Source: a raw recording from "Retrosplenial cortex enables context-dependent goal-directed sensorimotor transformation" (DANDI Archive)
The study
Thirsty head-fixed mice learn to lick for water within 1 s of a 3 ms whisker deflection, but only during one of two background noises, which alternate every 20 trials. Licking after a 10 ms tone is always rewarded. The authors ask how context changes the flow of cortical activity from sensation to movement.

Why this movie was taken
It is one of many recordings, here a calcium-insensitive control. Awake mouse PB196 carries tdTomato (line inferred), so brightness changes reflect blood, movement or stray light, not calcium. The left dorsal cortex is imaged through the skull by widefield fluorescence; single cells are not resolved. One grey panel shows dF/F, from -1.7% (black) to +6.1% (white). Anterior is right, lateral up, midline along the bottom; the top right corner is outside the brain. Pixels are 27.8 µm. The clip covers 0 to 29.85 s, 200 frames 0.15 s apart, each averaging 15 raw frames, so brief events are blurred. Each pixel's 25th percentile was subtracted; there was no haemodynamic, motion or bleaching correction. Pink noise (whisker not rewarded): whisker deflection 2.9 s, no lick response; tone 13.2 s, first lick about 14.0 s, water; no-stimulus trial 22.3 s, no lick response. Other movements are not listed.

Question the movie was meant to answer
Without a calcium signal, does brightness change around the stimuli, licking or at other times, and where?

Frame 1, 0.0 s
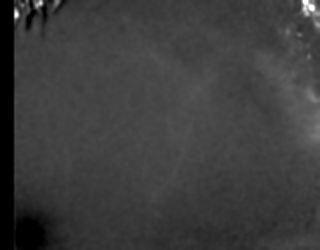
The left dorsal cortex of an awake, head-fixed mouse is at rest, 2.9 s before the whisker deflection, and most of it sits uniformly close to its own baseline. Normally, whisker input reaches barrel cortex through the thalamus, and activity can spread to whisker motor and frontal areas; licking engages tongue and jaw motor areas. Here tdTomato does not report that spiking. Its emission must cross blood-filled tissue, where haemoglobin absorbs light, so vessel dilation would generally dim cortex and reduced blood volume would brighten it. In other work, local activity dilates arterioles over about a second or more, while arousal and movement change blood volume across wide areas. The clip therefore tests what blood and motion contribute around the whisker stimulus, tone and licking.

Faint, slightly brighter branching lines through central cortex probably follow surface vessels, with a small difference in vessel calibre or position from baseline. The posterior midline corner is strongly below baseline, perhaps from blood in a large venous sinus or from changing light at the edge. Mixed bright and dark specks at the posterolateral corner, and bright ones at the anterolateral margin, partly outside the brain, more likely reflect movement or stray light. One frame cannot separate these causes.

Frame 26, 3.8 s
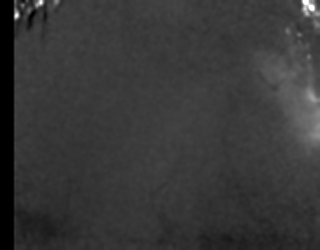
Blood content or brain position is fluctuating before the whisker moves. Midline vessels, probably veins draining toward the sagittal sinus, darken at 0.6 s, fade by 1.1 s, then darken in pulses that deepen until 2.5 s, 0.4 s before the deflection. They are weaker by 3.1 s and nearly gone by 3.8 s. Dark branches without paired bright edges favour transient filling with light-absorbing blood over simple sideways shift, though movement or focus could contribute.

Anterolateral cortex brightens around 0.6–1.2 s, dips, then peaks around 2.5–3.1 s, with a vessel left as a dark line. This could mean less blood in the tissue or stray light at the margin. The posterior midline corner clears by 0.6 s, then drops sharply near 1.4, 2.0, 2.5 and 3.0 s, mostly when the midline vessels are also at their darkest, so the two probably share an influence. These drops are faster than typical neurovascular dilation; breathing or an unlisted movement that changes venous pressure is one guess.

Central and lateral cortex, including the expected barrel region, dims slightly early and dips again by about 0.4% between 2.7 and 3.0 s, but the barrel region dips hardly more than its surroundings and shows no distinct focus. The largest signals peak before the deflection and therefore cannot be whisker-evoked.

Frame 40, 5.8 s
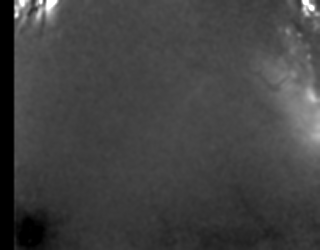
Blood volume or brain position swings one way and then the other, without a focus in the expected barrel region. At 4.1 s, 1.2 s after the deflection, the posterior midline corner darkens abruptly while the anterolateral margin flares, repeating the pairing seen at 2.5 s, before the whisker moved. The corner clears by 4.5 s and most of the cortex brightens, especially posteriorly, peaking near 4.8 s.

Surface vessels then stand out as bright branches, clearest around 5.1 s, including midline branches that were dark at 4.1 s. The same vessels reversing sign suggests they filled and then partly emptied of light-absorbing blood, perhaps as venous pressure rose and fell with an unlisted movement. A shift in depth or focus remains possible.

By 5.8 s the branches have faded and the corner and midline have dimmed again. Whisker-evoked dilation should dim barrel cortex locally, so this broad brightening fits it poorly; an arousal response to the stimulus cannot be excluded from one trial.

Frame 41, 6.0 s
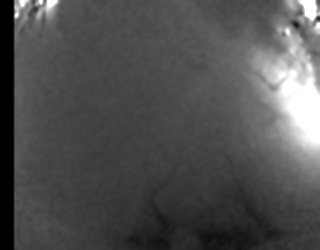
Anterior frontal cortex brightens abruptly while vessels near the midline dim, 3.1 s after the whisker deflection and with no listed stimulus or lick. Within one 0.15 s step, the anterior margin exceeds the display limit of +6.1%, and the increase fades smoothly into neighbouring cortex. Arteriole dilation and constriction are too slow to produce this, so a sudden body or facial movement that shifts the brain or admits stray light is more likely.

The lateral frontal vessel stays in place as a dark line, which argues against a large sideways shift. The midline branches darken again, as at 2.5 s. They may be filling with absorbing blood, as a movement that raises venous pressure could cause, but at the onset of locomotion other mice show less blood in these draining veins (PMC11931294), so the cause is uncertain; a focus change could do the same.

The posterior midline corner clears as the margin flares, so their earlier pairing was not fixed. The expected barrel region shows no focus. A frontal signal this large, without a calcium indicator, could be mistaken for premotor activity.

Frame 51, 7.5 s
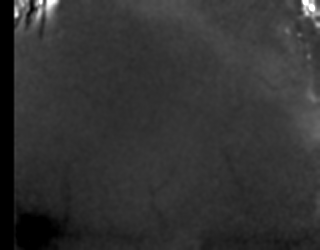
The frontal disturbance persists for about a second, then collapses as the brain or its blood content returns toward baseline. Anterior cortex stays beyond the display limit through 6.5 s, shrinks by 6.8 s, and loses most of its remaining excess between 7.2 and 7.5 s. These steps suit a held movement being released better than arteriole recovery. The lateral frontal vessel's dark line fades with the flare; uniform added light should not darken a vessel relative to tissue, so a focus shift or tissue losing blood while the vessel stays filled now seems likelier than simple stray light.

Midline branches sharpen at 6.5–7.0 s, with a posterior branch joining them, then weaken by 7.5 s, consistent with transient venous filling. The posterior corner darkens at 6.5 s, clears at 6.8 s, and is darkest at 7.5 s. This flicker weakens the sinus-blood explanation and points to movement, possibly breathing, at the edge.

The rest of cortex dims slightly and broadly, without a barrel focus.

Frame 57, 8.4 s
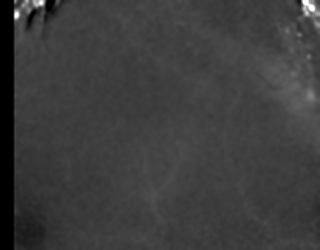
Midline surface vessels reverse sign again, probably emptying of absorbing blood after the held disturbance ends. Their faint dark branches at 7.5 s vanish by 7.7 s and are bright by 8.1–8.2 s, while central cortex brightens modestly; both are fading at 8.4 s. The same dark-to-bright sequence followed 4.1 s, so its return more than 5 s after the whisker deflection, with no new stimulus, makes a whisker-evoked explanation for the earlier brightening less likely. A focus change remains possible.

A separate, brief movement probably strikes at 8.1–8.2 s. The anterior margin dips below baseline, then flares within one frame and largely subsides by 8.4 s, as bright specks at the posterolateral corner turn dark and partly recover. The lateral frontal vessel's dark line returns with this flare, yet midline vessels stay bright, so frontal flares and vessel darkening are not one fixed process. The posterior midline corner flips from dark to bright and back within 0.5 s, too fast for arteriole dilation.

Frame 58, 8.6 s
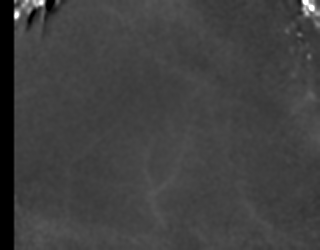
Surface vessels across the cortex are again transmitting more light, probably because they hold less absorbing blood, as the frontal disturbance finishes clearing. In a single 0.15 s step the forked midline vessel sharpens, and fainter branches emerge both in front of it and toward central-lateral cortex. At the same time the posterior midline corner swings from dark to slightly bright, joined by a band along the midline. The fading I noted at 8.4 s was therefore a brief dip.

Vessels and corner both weakened from 8.2 to 8.4 s and are brighter now, which suggests a shared fast influence, although at 8.1 s the corner was still dark while the vessels were already bright. Breathing, through venous pressure or slight brain displacement, is a guess; sampling this coarse cannot establish a rhythm, and focus shift remains possible.

Anterolateral cortex loses most of its remaining excess, and its vessel's dark line nearly disappears with it. The frontal patch and midline vessels thus change in opposite directions. The expected barrel region still shows no focus.

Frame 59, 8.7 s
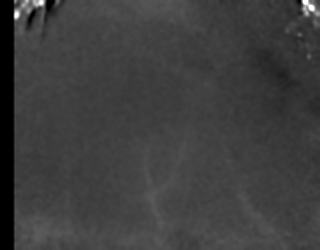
Lateral frontal cortex swings from slightly above baseline to below it within one 0.15 s step, so the frontal disturbance did not simply settle, as I suggested at 8.6 s. The deficit is a soft-edged oblique patch running parallel to the anterolateral margin, with a darker core and a weaker extension to the anterior edge, where the residual excess is gone. Extra absorbing blood would dim tissue this way, but arterioles dilate too slowly; brain displacement, a focus change or a brief venous pressure pulse during an unlisted movement is likelier. The anterior margin also dipped just before its 8.1–8.2 s flare, so this may be another phase of the same instability.

Midline vessels stay as bright as before, or slightly brighter, and the fainter central-lateral branches hold, so frontal tissue dims alone. This separation argues against a shared rise in blood across cortex and its veins. The posterior midline corner also remains bright. No stimulus is listed near this time, and the deficit is frontal, not in barrel cortex.

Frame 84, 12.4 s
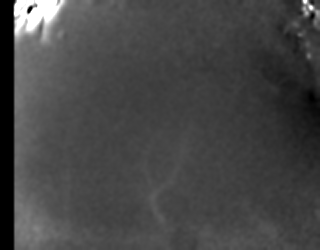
The brain probably shifts in two steps with unlisted movements, first posteriorly and then frontally, ending with its two ends changed in opposite directions. By 9.3 s anterolateral cortex has flared again from the dip at 8.7 s, supporting one unstable process, and it weakens by 10.4 s. Posterior cortex dims through 10.5 s, when midline vessels nearly vanish.

At 10.8 s the posterolateral specks flip from dark to bright within one 0.15 s step, saturating as the whole posterior edge brightens over the next 0.3 s. Anterolateral cortex flares in that same step, so this is not a simple tilt. The posterior edge remains bright for more than a second, so slower blood-volume change could contribute, though the abrupt onset favours movement. The anterolateral excess goes only later, by about 12.0 s, and by 12.4 s the same margin is below baseline.

The lateral frontal vessel darkens with the flare and may be faintly brighter than the darkened tissue at 12.4 s, as if it varies less than its surroundings. Midline vessels recover to weakly bright.

No stimulus falls here, so frontal cortex is already displaced from baseline 0.8 s before the tone.

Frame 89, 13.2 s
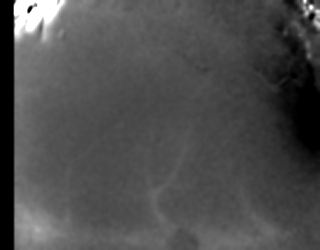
Rapid, probably breathing-linked changes in venous filling or brain position continue up to the tone. The posterior midline corner alternates between bright and dim, being bright at 12.4, 12.9 and most strongly 13.2 s, and back near baseline at 12.6 and 13.1 s. The forked midline vessel strengthens and weakens largely in step, which supports the shared fast influence suggested at 8.6 s. Peaks 0.3–0.5 s apart fit mouse breathing, but sampling this coarse could alias a faster rhythm such as heartbeat.

Frontal cortex darkens in pulses, deeply at 12.8 s, partly recovering, then falling below the display limit over a wide area at 13.2 s. Its lateral vessel is now a bright line with a dark segment alongside, so a small displacement or focus shift contributes.

The 13.2 s frame coincides with tone onset and precedes the first lick by about 0.8 s. Because the frontal deficit began earlier and arterioles cannot respond this fast, the tone need not be its cause.

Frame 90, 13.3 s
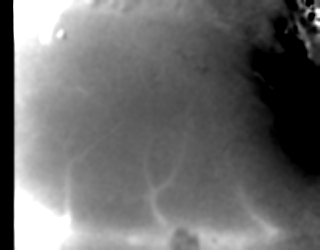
A much larger whole-brain disturbance begins within one 0.15 s step of the tone, about 0.7 s before the first lick, probably because the mouse startles or braces and its brain tilts or shifts. The frontal deficit spreads back and sideways below the display limit, while the posterior margin brightens and the posterior midline corner exceeds +6.1%. This exaggerates the opposed-ends pattern of 12.4 s and exceeds the earlier, possibly breathing-linked flicker. The deficit preceded the tone, but its sudden growth makes a tone-triggered movement plausible; one trial cannot exclude coincidence.

Midline and posterior vessels brighten in place without paired dark edges, so they may be losing absorbing blood, or focus may be changing. The lateral frontal vessel survives as thin bright segments within darkened tissue. Arterioles cannot respond this fast, and the deficit's sharp lateral edge suggests altered light or shading.

The expected barrel region brightens only diffusely. Posterolateral brightening near auditory areas continues along the whole posterior edge, so it is not a distinct auditory focus.

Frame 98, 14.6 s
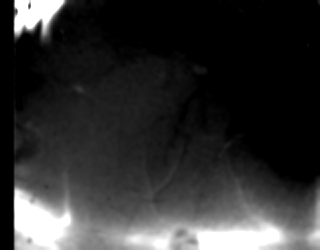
The brain probably holds its displaced state through the first lick, then most of the dorsal cortex dims within half a second as licking begins. From 13.5 to 14.1 s the frontal deficit creeps backward and the midline band passes +6.1%, with no step at the lick itself, near 14.0 s. Between 14.1 and 14.6 s central cortex sinks below baseline and the posterolateral margin flips from bright to dark. The posterior corner and midline stay saturated, so the contrast is now midline against lateral and frontal, and the simple front-to-back tilt I favoured no longer suffices.

A dark branch emerges in central cortex beside the still-bright forked vessel. It could be a dilating surface artery, since dilation can begin this soon after the tone or a movement, and added blood may contribute to the broad dimming. The speed and size at the margins still favour licking-related movement. Saturation hides any focus in tongue and jaw areas, and the barrel region shows none.

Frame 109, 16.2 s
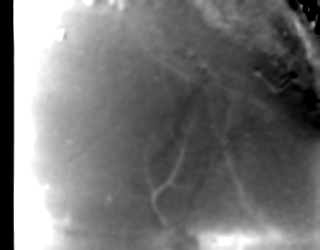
The brain probably holds its licking-associated position for more than a second, then is abruptly released or shifted. The broad frontal and lateral deficit changes little through 15.9 s, yet by 16.2 s most of it has gone, central cortex has brightened, and the whole posterior edge exceeds +6.1%. Arterioles could not clear that much blood in 0.3 s. Mixed bright and dark texture at the anterolateral margin also indicates displacement. Whether licking stopped is not recorded.

The vessels separate two processes. The stem and shorter limb of the forked midline vessel turn dark at 14.8–15.2 s, then the whole fork becomes strongly bright from 15.6 s, perhaps as a vein fills and empties, though focus may contribute. The dark branch beside it deepens until about 15.8 s and survives the jump, about 3 s after the tone. Its smooth course and persistence strengthen the case for a dilated surface artery. A thin dark posterior line runs along the oblique limb of the posterior vessel, which was bright until about 14.6 s, so it is more likely a vein refilling or going out of focus than a second artery. Barrel cortex shows no distinct focus.

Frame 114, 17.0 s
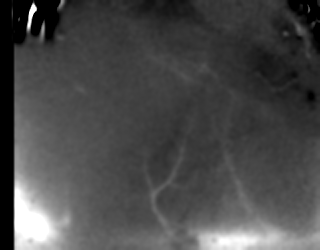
The brain is probably settling from the displacement that ended the licking-associated state, in a second abrupt step 3–4 s after the tone. Cortex brightens a little further to about 16.4 s, then dims broadly between 16.6 and 17.0 s. The posterior excess withdraws to the midline corner, while the posterolateral specks flip from saturated to dark. Arteriole dilation could dim cortex, but not invert that margin so quickly. Anterolateral cortex partly recovers, darkens again at 16.8 s and lightens by 17.0 s, so the frontal deficit is still unstable.

The forked midline vessel stays bright throughout, and the midline frontal band remains near or beyond the display limit, so neither follows the posterior edge. The dark branch beside the fork fades gradually to a weak smudge, as a dilated artery recovering its calibre might, although softer focus could hide it. The posterior vessel's oblique limb turns from dark to bright within 0.15 s and later vanishes, too fast for arterial dilation and more like a change of focus or venous filling. Barrel cortex still shows no focus.

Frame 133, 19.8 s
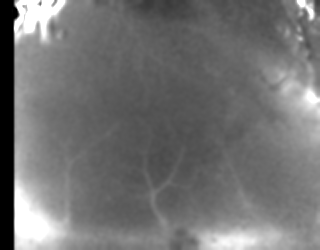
The brain probably rocks front to back again with unlisted movements, while blood content changes more slowly beneath. Posterolateral cortex sinks below the display limit by 17.4 s, stays partly there through 18.8 s, flashes brighter at 18.9 s, darkens at 19.1 s, then brightens abruptly at 19.2 s, passing +6.1% along the posterior edge at 19.4 s. Anterolateral cortex is opposite at two moments: bright at 17.9 s, and dark with ridged texture at 19.4 s. Both margins are bright at 19.8 s, however, so tilt alone is insufficient.

Central cortex climbs from about −0.5% at 17.9 s to +0.5% at 18.6 s, slips back to baseline by 19.1 s as the posterior margin jumps about, and rises again to +0.8% by 19.8 s. Falling blood volume after the earlier movement could contribute to the climbs, but the relapse fits movement better. The smudge beside the fork has faded by about 18 s, fitting an artery regaining its calibre roughly 5 s after the tone.

The posterior vessel is dark at 17.9 s, faintly bright by 18.6 s and clearly bright from 19.4 s, switching with the tissue around it, whereas the fork and frontal midline band stay bright. That suggests local focus change or venous emptying. No listed stimulus or barrel focus explains these swings.

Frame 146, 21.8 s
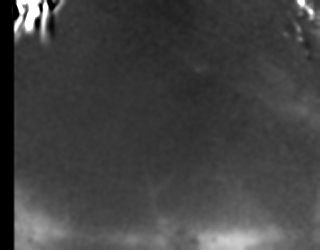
Blood probably refills the cortex and surface vessels gradually, then a sudden movement shifts the brain back toward its baseline position. Most of the cortex brightens to a peak near 20.1 s, when the forked, posterior and frontal midline vessels are sharply bright and so probably low in absorbing blood. Central cortex and the vessels then fade together over about a second, slow enough for arterioles to dilate and veins to refill.

The posterior vessel is nearly gone by 21.5 s while the posterior edge stays bright. This corrects my view that it switches with surrounding tissue, and favours venous refilling, though focus drift remains possible.

Between 21.5 and 21.8 s, the posterior edge and anterolateral flare collapse together, and the posterolateral specks break into bright and dark pairs: displacement, not vasomotion. Most cortex ends near baseline, but the midline stays bright. All this precedes the no-stimulus trial at 22.3 s, so spontaneous changes alone can span much of the cortex.

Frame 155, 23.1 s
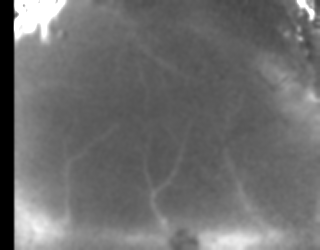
Surface vessels and the cortex around them are probably losing absorbing blood again, after a movement quickly undoes the brain shift seen at 21.8 s. By 21.9 s the anterolateral flare is back and the posterolateral specks are mostly bright again, so that return toward baseline position was brief. Central cortex stays dim until 22.2 s, then lifts broadly by 22.5 s.

The forked, posterior and frontal midline vessels emerge together with this lift and sharpen through 23.1 s, when fainter branches reach central-lateral cortex. Meanwhile the posterolateral specks barely change, and the vessels brighten in place without paired dark edges. Steady position with progressive brightening favours venous emptying or vasoconstriction over continued displacement, although the initial step is fast and a focus change could contribute.

The posterior edge was already brightening at 22.2 s, before the no-stimulus trial at 22.3 s. With no stimulus or lick response, this widespread rise could be mistaken for cortical activation.

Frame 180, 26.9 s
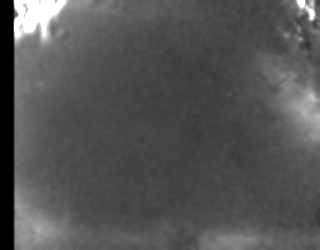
Blood probably refills the cortex and its surface vessels, drains partly, then refills again, all without a listed stimulus. The forked, posterior and frontal midline vessels weaken at 23.7 s and are nearly invisible at 24.3–24.9 s, when central cortex is darkest. They return with brighter tissue by 25.6–26.3 s, then vanish as cortex dims modestly at 26.9 s. The widespread rise at 23.1 s was therefore one phase of a recurring swing. Vessels and the tissue between them change together, which suggests shared blood volume or venous pressure. The last fade begins near 26.1 s, but its largest drop comes within the final 0.15 s step, quick for arterioles alone, so focus change or movement may contribute.

Anterolateral cortex runs on a different schedule: it flares past the display limit at 23.7 s as the vessels weaken, collapses by 24.3 s, dips briefly below baseline near 25.4 s and is only back at baseline at 25.6 s as they return, then brightens and outlasts them at 26.9 s. Movement or focus shift still fits this margin better. The posterior midline corner largely follows the vessels. Barrel cortex shows no focus.

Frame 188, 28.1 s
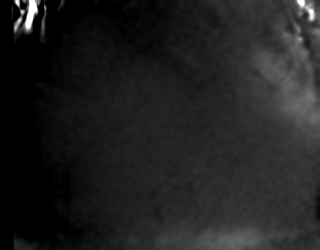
The brain probably tilts or shifts abruptly, just after surface vessels fill with absorbing blood. The forked and frontal midline vessels, nearly invisible at 26.9 s, appear as dark lines by 27.4 s and persist at 27.6 s, as the cortex around them slips gently from about +0.5% to baseline. This extends the earlier fading past baseline, consistent with filling of veins and tissue together, although a small focus change could contribute.

Between 27.6 and 27.9 s nearly the whole cortex drops below baseline, and by 28.1 s the posterior edge is below the display limit. The posterolateral specks shrink and break into dark and bright streaks, supporting displacement. Added blood may contribute to the broad dimming, but arterioles act too slowly to explain its abruptness. The dark vessels then lose contrast against the dimmed tissue.

The anterolateral excess only weakens, leaving a front-to-back gradient. The posterior midline corner was bright while the vessels were dark, so it does not reliably follow them, contrary to my last note. With no listed stimulus, even a cortex-wide drop needs no neural signal.

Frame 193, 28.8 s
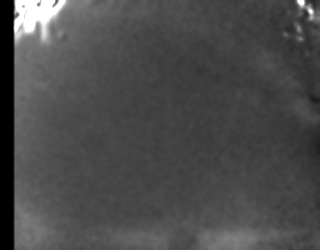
The brain probably returns from its abrupt shift first, and absorbing blood then drains more gradually from the cortex and its surface vessels. By 28.2 s the posterior edge has jumped from below the display limit to near baseline and the posterolateral specks are bright again, too fast for arterioles. Central cortex stays below baseline through that step, and the forked midline vessel reappears as a dark line, so it probably stayed filled while displacement or blur hid it.

Central cortex then rises smoothly to slightly above baseline by 28.8 s as the fork fades into it, consistent with falling blood volume, although focus drift could do the same. The cortex-wide dimming at 28.1 s therefore probably contained more blood than I allowed, with displacement dominating mainly at the posterior edge.

Anterolateral cortex loses its excess as the centre brightens, flattening the front-to-back gradient. Barrel cortex shows no focus, and no stimulus is listed.

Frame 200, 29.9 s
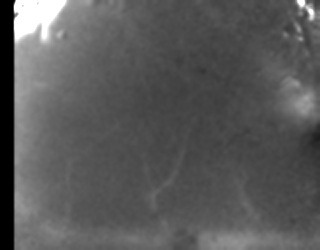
Surface vessels probably keep losing absorbing blood, completing the swing from dark at 28.2 s to bright. The frontal midline vessel emerges first, at 28.9–29.1 s, followed by the fork, then the posterior vessel and faint central-lateral branches by 29.4–29.6 s. The posterolateral specks barely change meanwhile, which favours venous emptying over displacement, although focus drift remains possible.

Anterolateral cortex follows another course: it darkens by 29.1 s, exposing a thin bright vessel, recovers by 29.4 s, then flares abruptly at 29.7 s. The posterior edge brightens and the specks merge in that same step, so a sudden movement is likely. Because both ends brighten, simple tilt cannot explain it. The frontal vessel and lateral branches soften, but the fork persists.

No stimulus is listed here. Across the clip, barrel cortex never shows a distinct focus, while blood and movement can probably produce large, widespread signals without calcium. The strongest change came around the tone and licking, but one trial cannot establish causation.

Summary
In cortex, neural activity dilates arterioles, while movement and arousal alter blood volume and brain position. tdTomato does not report calcium, but haemoglobin absorbs its light, so blood and movement still change its signal. From 0 to 12 s, surface vessels probably filled and emptied repeatedly, darkest at 2.5 and around 7.0 s and bright at 5.1 and 8.1 s, while anterolateral cortex flared abruptly, most strongly at 6.0–6.5 s, and the posterior margin jumped at 10.8 s, probably with movement. The whisker deflection at 2.9 s produced no distinct barrel focus.

Just after the tone, at 13.3 s, frontal cortex fell below the display limit as the posterior margin and midline brightened, suggesting a startle or bracing movement that shifted the brain. Lateral and central cortex dimmed at 14.1–14.6 s, just after the first lick. Most of this broke up abruptly by 16.2 s. After a broad peak near 20.1 s, cortex was near baseline by 21.8 s, except at the midline. Spontaneous swings continued, with a cortex-wide drop at 27.9–28.1 s and bright vessels by 29.4–29.9 s.

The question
The movie answers this partly. Brightness clearly changes without calcium, in all periods. The 3.1–3.8 s frames show no distinct barrel focus: the barrel region stays within about 0.05% of its surroundings, through a small dip they share. The largest change follows the tone (13.3 s), in frontal, posterior and midline cortex, and extends around licking (14.1–14.6 s) to central and lateral cortex. Widespread changes also occur without a listed stimulus (6.0, 19.4–20.1, 27.9–28.1 s), and the rise at 22.5 s, near the no-stimulus trial, had begun at the posterior edge by 22.2 s. One trial of each type cannot show which changes are evoked. In another recording from this mouse, a similar frontal drop follows both tones within about 0.3 s, but it also recurs without a listed stimulus. Sounds can evoke body movements within 50 ms in other mice (PMC9905016), so a tone-triggered movement is plausible. Blood, movement and stray light cannot be fully separated, and display saturation or averaging may hide small or brief responses.

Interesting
1. The anterolateral specks keep one pattern before the tone, lose it after 13.3 s, and hold a different one from about 19.4 s to the end. The posterolateral specks had already shifted at 10.8 s. The brain may have settled into a new resting position. The frontal midline stays bright after the tone but decays steadily, from about +4% at 17–21 s to +1% at 27–30 s, while the specks hold, so slow sinus refilling or relaxation is a separate possibility. Moderate confidence. Test by image registration across trials, with body video.

2. A dark branch beside the forked vessel appeared about 14.1 s, deepened smoothly until 15.3–15.8 s, outlasted the 16.2 s jump and faded by about 18 s. It may be an artery dilating with arousal or licking. Low to moderate confidence. Test with two-wavelength reflectance imaging and two-photon measurements of its diameter.

3. Surface vessels repeatedly switched between dark and bright, sometimes while the marginal specks barely changed (22.5–23.1, 28.9–29.6 s). Venous volume may swing with breathing, posture or arousal; in other mice, draining veins lose blood at the onset of locomotion (PMC11931294). Moderate confidence; focus drift is the main alternative. Test with respiration, pupil and body recordings alongside reflectance imaging, using the unaveraged frames for fast rhythms.

